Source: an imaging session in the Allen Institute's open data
# A motor cortex cell that pulled the water in and let go when the mouse licked

When a mouse learns to steer a water port with one cortical neuron, that neuron usually fires a burst just before the reward. The cell in this session did nearly the opposite. It stayed bright while the mouse waited, drew the port in at a steady pace, and dimmed as the tongue came out. The port slowed to a third of its speed just short of the goal, and the water arrived with the cell near its dimmest.

The cell also brightened by a third, enough to keep earning water as the task became six times harder, before fading in the last five minutes. The rise looks like learning. But the cell brightened as much between trials as during them, which cost the mouse rewards, and a neighbour with no control over the port eventually brightened even more. The dimming, too, seems to have two parts: a jolt of the brain as the mouse starts to lick, and a longer fall, seen in three of 20 cells, that may be neural.

## The circuit and the task

The upper layers of primary motor cortex combine sensory, thalamic and frontal input and pass the result to deeper output neurons. A brain-computer interface tests how flexible this circuit is by making reward depend on one chosen cell, the conditioned cell. In a published version of this task, mice raised that cell's activity within tens of trials while most other cells changed little. Brief bursts moved the port, mostly in the last second before reward (Daie and colleagues, 2026, preprint).

Here, 20 hand-picked cells were imaged 58 times a second, 120 µm deep in the primary motor cortex of a head-fixed, six-month-old female mouse. Three minutes of rest were followed, eight minutes later, by 29 minutes of task. On each trial the port withdrew 7 mm and a tone sounded. The port then advanced at a speed set by how far the conditioned cell's fluorescence exceeded a fixed threshold. If it arrived within 10 seconds, a lick released water. Licks were sensed only when the tongue touched the port. After a reward and a three-second pause, the cell had to stay dim for 0.2 seconds before another trial could start.

The mouse succeeded on 124 of 134 completed trials. The experimenter made the port less responsive five times, so that the last 57 trials, called late trials below, needed 6.3 times as much signal above threshold as the first.

The cell type is unknown. The mouse carried a Cre-dependent Cas9 gene, but the records name no virus, gene target or indicator, and I assume the fluorescence reports calcium. The cells lacked the rare, large flashes typical of upper-layer pyramidal neurons. They wavered almost symmetrically around a high level, typically by about 5%. Continuously firing cells such as interneurons could look like this, but so could cells overloaded with indicator or surrounded by bright background. For that reason I speak of brightness and not of firing.

## Licking put a brake on the port

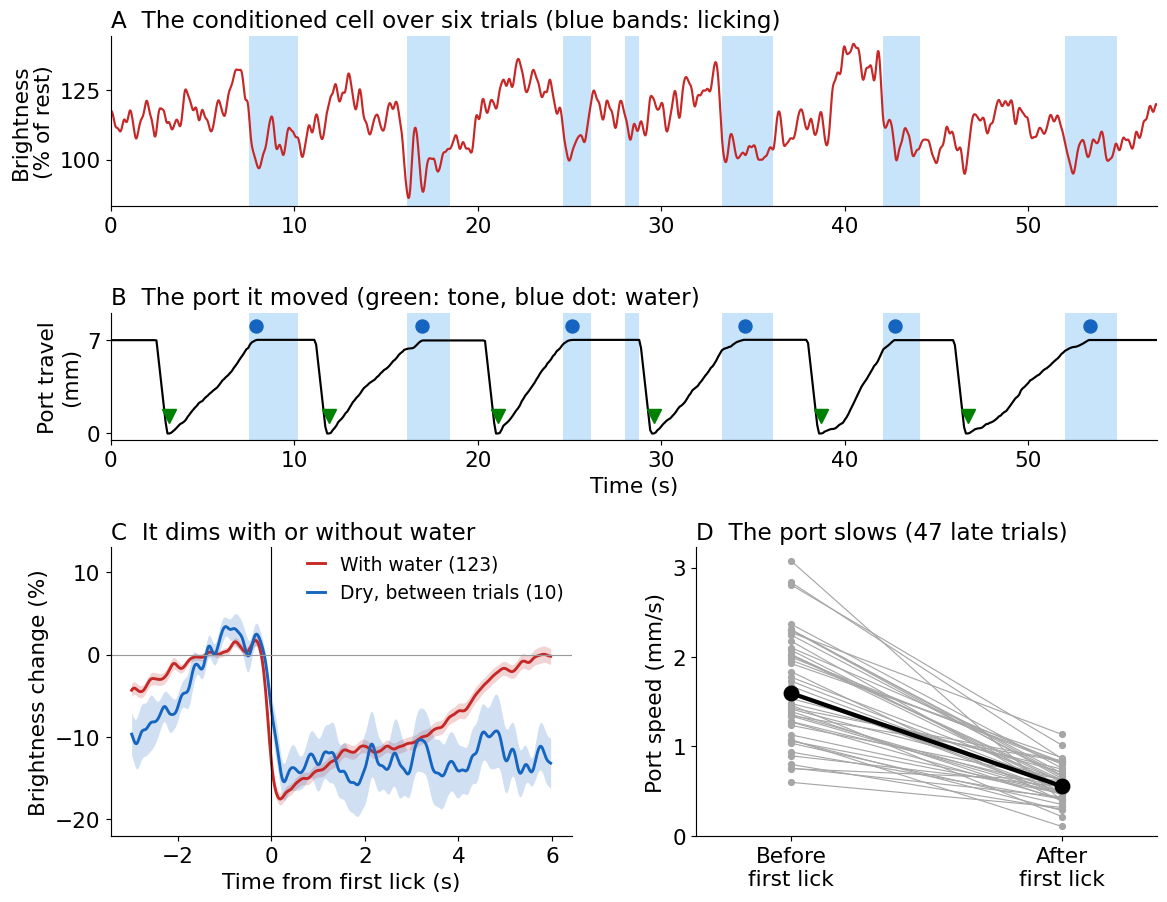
The conditioned cell dimmed at the start of 134 of 136 licking bouts, by 17% on average, and stayed about 13% down for the rest of the bout. Water was not needed. In all ten dry bouts between trials, with the port standing still, the cell also dimmed, by 15% on average. In 46 of 48 late rewarded trials, it was dimmer in the last second before reward than earlier in the same trial.

This mattered because the mouse started licking before the port had arrived. In late trials, the first contact came anywhere from 2.7 to 8.0 seconds after the tone, but at a consistent place, a median 0.7 mm short of the goal. That is probably where the port came within reach. In all 47 late rewarded trials with such an early lick, the port then slowed, from a median 1.6 to 0.55 mm per second. A modest dimming had this large effect because only brightness above the threshold counted, and the threshold lay about a quarter below the cell's working level.

The brake added about 0.7 seconds to a journey of 4.9 seconds. The mouse showed no sign of learning to hold back: its first lick came at much the same distance in the opening trials (0.6 mm). An act that normally secures water now delayed it, through a loop running from the port to the tongue to the cell's signal and back to the port.

The cell gave little warning of the lick. In late trials it showed no build-up over the preceding two seconds (−0.4 ± 1.0%, mean and standard error). Before the ten dry bouts it did rise, by about 10%, and measured from before that rise the fall that followed was only about 6%. The rise was not reliable before licks that followed at least six seconds without licking, so a preparatory signal remains just a hint.

## The brain jolted, but three cells stayed dim after it settled

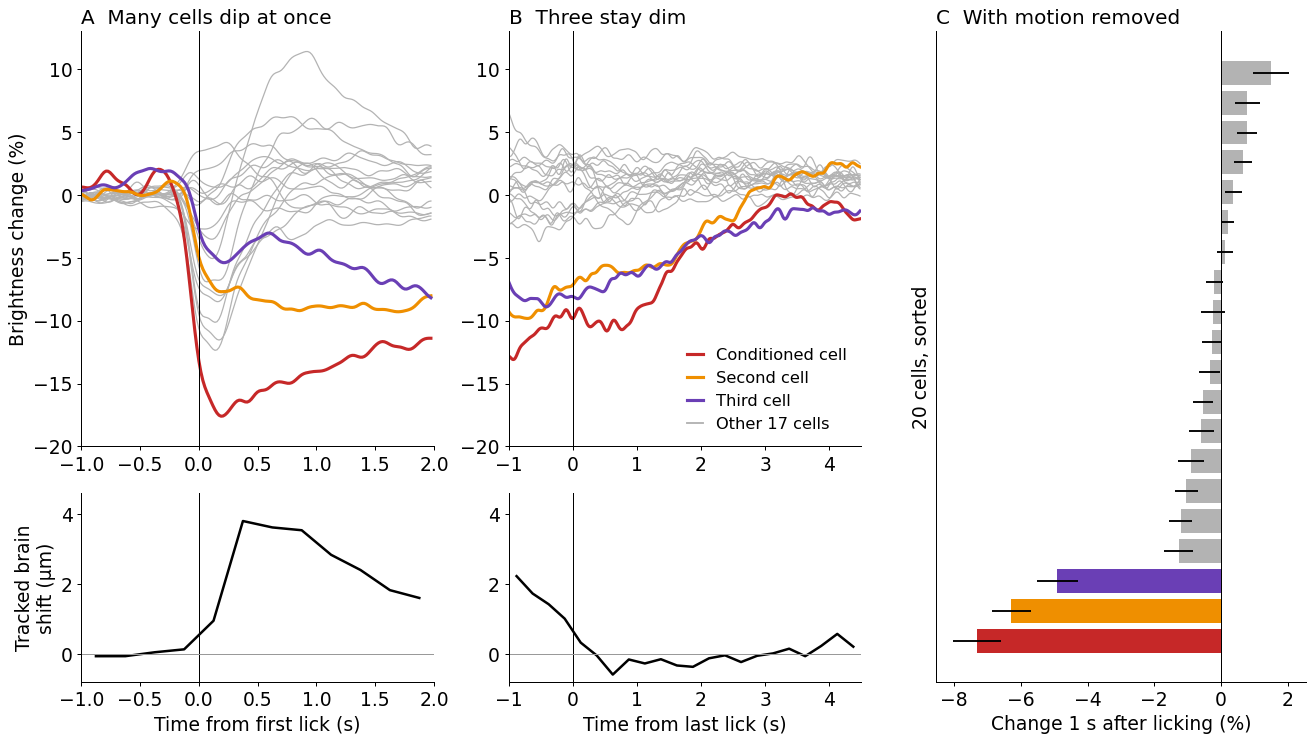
The abrupt start of the dimming is probably in part mechanical. Twelve of the 20 cells dipped at the first lick and two brightened. The conditioned cell made most of its fall in about 0.15 seconds and was halfway down before the tongue touched the port. Meanwhile the brain slid sideways by about 4 µm. The microscope's motion tracker updated only twice a second, and most of the dipping cells snapped back at the moment it did, as expected if their measuring windows had slipped and then caught up. Tissue movement is known to distort the apparent link between calcium signals and behaviour (Ryan and colleagues, 2020). Here it predicted a median 22% of each cell's second-to-second variance, and 25% for the conditioned cell.

But the conditioned cell did not snap back. When the tracker caught up, it recovered only from 18% to 13% below its earlier level. Even in the 16 bouts with almost no tracked shift, it was 11% down a second after the first lick. Because licking and motion go together, crediting motion with everything they share leaves just 4 points of the 13% dimming, whereas allowing each its own effect leaves about 10. The sideways slide therefore probably sharpened the onset of the brake but did little to hold it on. Movement in depth, which the tracker measured poorly, could have added more.

The dimming also outlasted the movement. The brain was back in place within half a second of the last lick. One second after that lick, however, the conditioned cell was still 9% below its earlier level, and two other cells were each 6% below theirs. All three took nearly two seconds to recover halfway. With motion removed, their deficits were 7.3%, 6.3% and 4.9%, far outside what randomly timed bouts produced. The other 17 cells all lay between −1.3% and +1.5%. The same three stood out in each half of the session.

My reading is that these three cells are active while the mouse waits and lose drive when it turns to drinking. There is a precedent in food handling, where motor cortex activity rises as mice manipulate food and falls as they hold it and chew (Barrett and colleagues, 2026, preprint). The cells might follow a posture or limb effort that stops during licking, or they might be inhibited by circuits that control the mouth. Both are guesses. Shading by a nearby blood vessel could also dim a few cells for seconds, and this recording cannot exclude it.

## The three cells were only loosely a group

The three shared a time course but differed in detail. The second cell, like the conditioned one, stayed dim after dry licking. The third fell by 7% after rewarded bouts and not at all after dry ones. It may follow drinking itself, but there were only ten dry bouts, and nine of them ran straight into the start of a new trial.

One moment-to-moment partnership changed with context. At rest, with motion removed, the conditioned cell fluctuated with the third cell (correlation 0.47). During the task, with motion and average task responses removed, this fell to 0.10, and no three-minute stretch reached 0.3. Its link with the second cell was weak in both settings (0.02 and 0.23), a difference no larger than that between stretches of the task. In the task the second and third cells correlated at 0.33, against 0.13 for the average pair. Across all 190 pairs, the pattern at rest resembled the pattern in the task moderately (about 0.5, against 0.6 to 0.8 for equally short stretches of the task itself).

A tightly interconnected trio should have stayed together in both settings. My guess is that these cells receive different mixtures of input, with drinking bringing them briefly into step. The rest period was short, though, and leftover motion can also create correlations.

## The conditioned cell raised its level between trials as well as in them

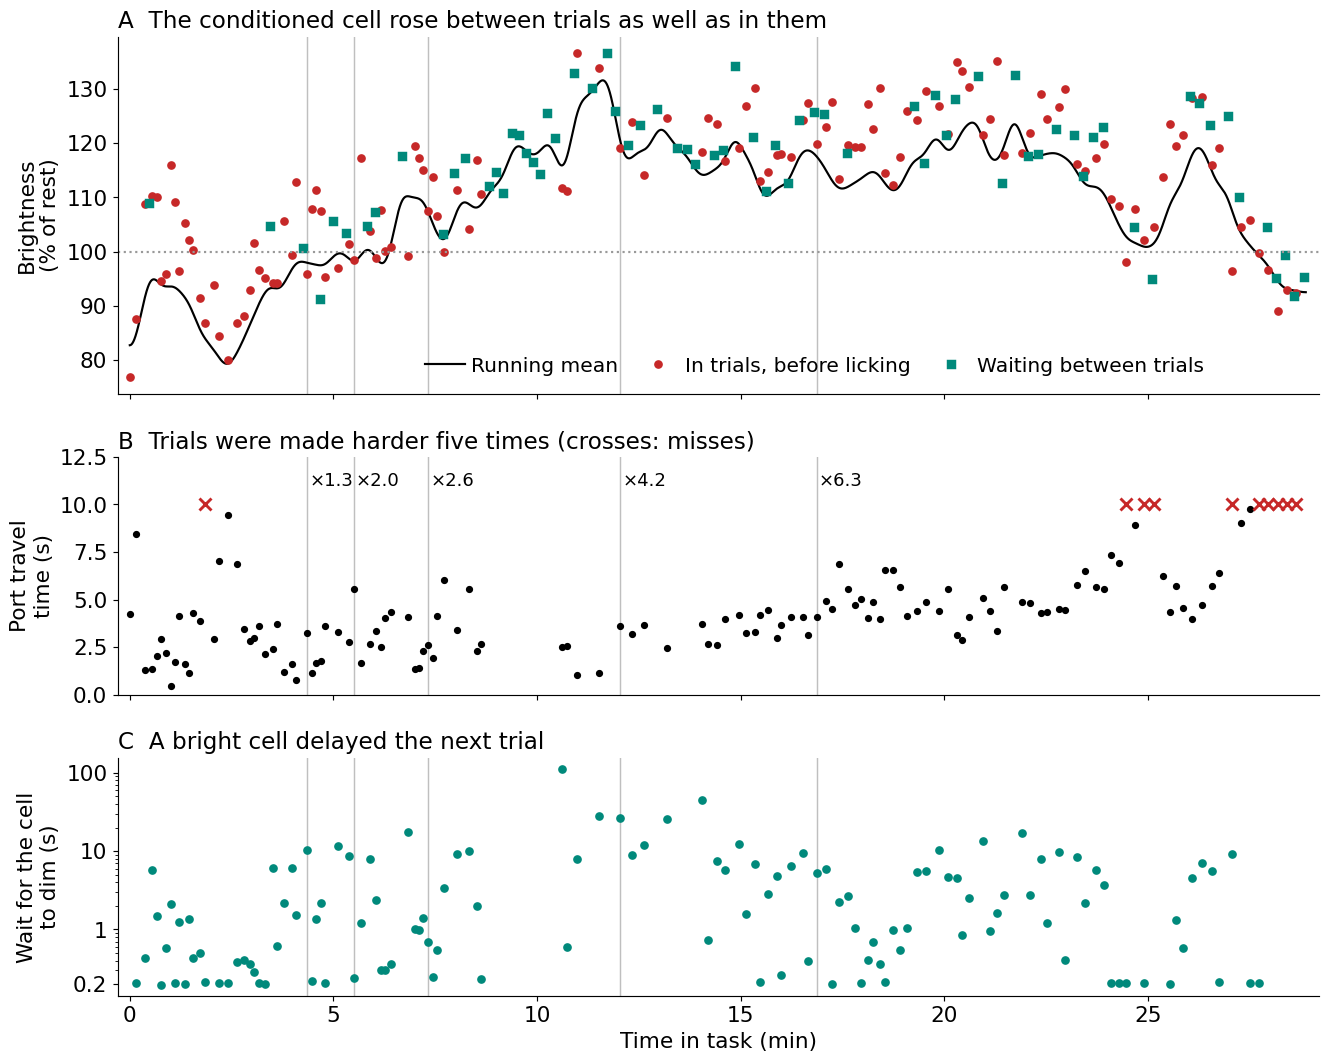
In the first 20 trials, the conditioned cell averaged 87% of its resting brightness. By minutes 17 to 24 it averaged 117%, a rise of 34%. The time it spent above threshold grew from 36% to 94%. The change made success reliable. At the level the cell held before licking in the first 29 trials, only about nine of them would have succeeded at the final setting, and its resting signal would likewise have won about three trials in ten. In minutes 17 to 24 the mouse won all 34.

But the rise had little to do with when a trial was running. In the fixed pause after each reward, the cell gained 32% over the same period. During the port's approach it was no brighter than in the neighbouring lick-free waits (−0.9 ± 0.9%, 76 trials), although waits last only while the cell is bright, which could hide a trial-related gain of 4 to 10%. In minutes 17 to 24, a trial started at any random moment would have succeeded, taking a median 4.9 seconds against 4.4 for the real starts. The cell even climbed from 112% to 120% of rest during one long wait with no tone, port movement or water. Nor did it answer the increases in difficulty. Its level in the five trials after each step was within 3% of that in the five before.

The cell did appear to respond to the tone, but this depended on what had just happened. When a trial followed closely on the previous drink, the cell brightened by 8% at the start (55 trials). After a longer wait without licking, it only rebounded, by about 5%, from the dip needed to open the trial, and ended no brighter than a few seconds earlier (0.1 ± 1.4%, 34 trials). Much of the apparent response is therefore probably recovery from drinking or from that dip, though a small true response could be hidden here too. The nine trials that followed misses gave mixed results, from a 13% fall to a 27% rise. The port was thus driven mainly by a level that changed over minutes, interrupted by licking.

## A bright cell locked the mouse out

The task asked for two things, a bright cell during trials and a dim one between them. This cell supplied only the first. The median wait for it to dim grew from 0.4 seconds in the first 20 trials to 9 seconds around minutes 8 to 15. The longest wait was 113 seconds. In all, these waits consumed 36% of the session.

As a result, rewards fell from 6.5 a minute at the first setting to 2.5 a minute at the fourth, roughly minutes 7 to 12, although the mouse missed no trial in that second stretch. The longest wait did much of the damage, and without it the rate was 4.2. Rewards recovered to 4.8 a minute in minutes 17 to 24. The likely reason is that making the port less responsive also loosened the definition of dim, from 96% of resting brightness at the first setting to 119% at the last.

Licking, which hindered the mouse during trials, seems to have helped between them. Of 22 occasions when it began licking the dry port during a wait, nine were followed within 2.5 seconds by the end of the wait, where chance predicts five (p = 0.03). The evidence is modest, and nothing shows that the mouse did this on purpose.

The lockout bears on whether the rise was learned. A mechanism that maximised water per minute should have confined the rise to the trials. A simpler rule, strengthening whatever drive preceded each reward, could have raised the cell's level without regard to timing. So could a process unrelated to reward.

## The neighbours drifted too

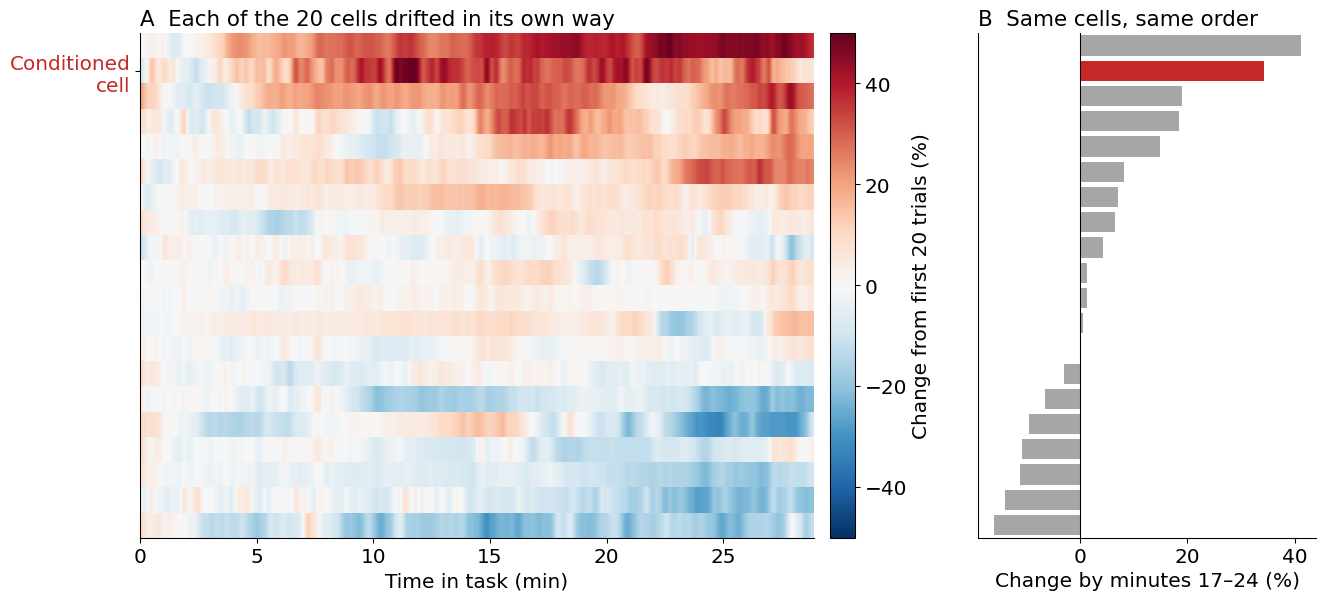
Slow changes were common in this patch of cortex. Over the session, the median cell's half-minute averages spanned 32% of its mean brightness, while the average of all 20 cells spanned only 9%. The drifts ran in different directions, with a mean correlation between cells of 0.04. A change in laser power or a uniform effect of arousal would not produce this pattern.

Between the opening trials and minutes 17 to 24, five cells brightened by more than 10% and four dimmed by more than 10%. The median change was 1%. The conditioned cell's 34% ranked second, behind a cell that gained 41% without controlling anything. It had led all 20 in minutes 8 to 12, and it slipped to seventh by the end. Second of 20 is compatible with selective learning, but a cell picked at random would rank that high one time in ten. Measured against the earlier rest period, its level in minutes 17 to 24 ranked only sixth.

Focus may explain some of the drift. At 27 minutes the estimated imaging depth, which had strayed since minute 24, jumped back by about 8 µm. The conditioned cell dimmed by 15%, 14 of the other 19 cells brightened, and the mouse missed six of its last eight trials. In the final five misses the port stopped short of the usual licking distance, so the lack of licking there need not mean that the mouse had lost interest.

Focus is unlikely to be the whole story. The cell had already sagged for three misses around minute 25, and a 5 µm jump in the same direction at 14 minutes did not dim it. Estimated depth was also nearly steady through the first ten minutes, when the conditioned cell made most of its climb. Slow changes in each cell's own firing or resting calcium remain possible.

## What this session shows

In this one mouse, a continuously bright cell in superficial motor cortex operated the interface without a burst before reward. Its signal fell with licking, and that fall delayed the water. Three of 20 cells stayed dim for two to three seconds after licking ended, which is the best evidence here for a neural signal tied to behaviour.

The session does not establish that the circuit learned. The conditioned cell changed in the rewarded direction, but it did so between trials as well, at a cost in water, and among neighbours that also drifted widely. Because the interface added up brightness above a fixed threshold, it rewarded any lasting rise, whether that came from plasticity, from the animal's state or from the optics.

